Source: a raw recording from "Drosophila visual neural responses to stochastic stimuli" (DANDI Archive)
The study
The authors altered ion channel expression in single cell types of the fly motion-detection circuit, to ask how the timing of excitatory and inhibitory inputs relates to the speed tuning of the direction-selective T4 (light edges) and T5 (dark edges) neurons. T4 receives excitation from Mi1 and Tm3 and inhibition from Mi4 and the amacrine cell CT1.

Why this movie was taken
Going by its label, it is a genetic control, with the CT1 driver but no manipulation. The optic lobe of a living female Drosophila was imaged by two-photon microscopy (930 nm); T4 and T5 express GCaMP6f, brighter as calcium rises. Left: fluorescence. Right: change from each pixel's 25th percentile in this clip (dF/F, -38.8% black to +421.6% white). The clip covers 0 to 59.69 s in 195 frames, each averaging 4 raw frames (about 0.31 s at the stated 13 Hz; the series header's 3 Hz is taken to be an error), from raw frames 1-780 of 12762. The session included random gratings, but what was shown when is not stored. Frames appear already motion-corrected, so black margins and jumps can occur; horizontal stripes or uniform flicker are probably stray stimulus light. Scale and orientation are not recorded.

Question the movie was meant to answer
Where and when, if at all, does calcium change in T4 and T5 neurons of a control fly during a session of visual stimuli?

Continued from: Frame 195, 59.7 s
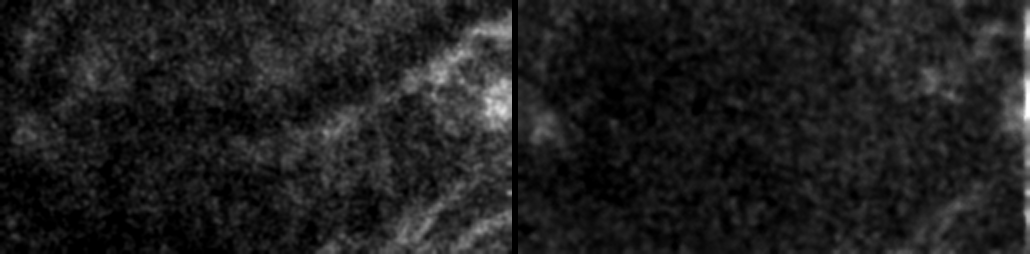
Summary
T4 and T5 neurons turn offset, differently timed excitation and inhibition into direction-selective depolarization. This opens calcium channels, and GCaMP6f reports the calcium that enters. In this control fly most T4/T5 neurites stayed near baseline, and small groups became active in turn. A bright cluster present at 0.0 s was silent by 1.2 s; it resembles a late stage of the wave seen at 12.9 s.

The clearest activity was four travelling waves in two opposite directions. Two crossed the neuropil on the far side of the curved band, toward the rounded neuropil: a strong one at 11.4–13.5 s and a weaker one at 24.0–25.8 s. Two ran along the curved band, away from the rounded neuropil: one at 33.8–35.4 s and a stronger one at 45.5–47.7 s. Each left a fading wake as calcium cleared. This fits neighbouring columns of a retinotopic map (PMC5435463) excited one after another by a passing edge. Between the waves, groups beside the rounded neuropil rose without travelling at 8.6–12.9, 20.9–23.4 and 57.2–59.1 s, and single sites stayed active for seconds. Small tissue movements and slow focus drift probably shaped some weaker changes, including the slow rise and fall of the opposite cluster.

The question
Calcium clearly changes in T4/T5 neurites, mostly in small groups driven in sequence rather than across the whole field. The best evidence is the four waves; the frame at 47.1 s shows several strongly active neurites while the resting band remains visible. Stimulus times are not stored, but two other control flies show sweeps in the same directions at about 12, 34 and 46 s, and activity in all four flies compared, one of them with CT1 manipulated, rises and falls together. A timed visual stimulus is therefore the likely cause of the main events. The slow, local events are less certain. T4 cannot be told from T5, and neither layers nor speed tuning can be assigned.

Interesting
The strong waves in the two regions ran in opposite directions. The band also shows a faint run during the second wave toward the rounded neuropil, and the neuropil beyond it shows weak ones during the band waves. This could be direction selectivity, with T4/T5 cells of opposite preference lying in different places. I am fairly sure of the directions, less so of the cause, since light from the strong response or a different focal depth could mimic the weak runs. Mapping preferred direction at each site would test it.

Activity patterns repeat every 12.3 s: the two waves in each direction are that far apart, and the same interval appears in the three other flies examined. A stimulus shown twice per direction, perhaps a light and a dark edge driving T4 and then T5, would explain this. I am confident of the interval, but the edge polarity is a guess. Aligning the recording to the stimulus log would test it.

One band spot stayed bright from about 36 to 41 s, where the front of the first band wave had been at 34.8 s. Its cells may receive lasting input or keep firing after the wave. I am moderately sure it is activity, since slow focus drift remains possible. Imaging with a calcium-insensitive red marker, and voltage imaging of T4 or T5 alone, would separate these.

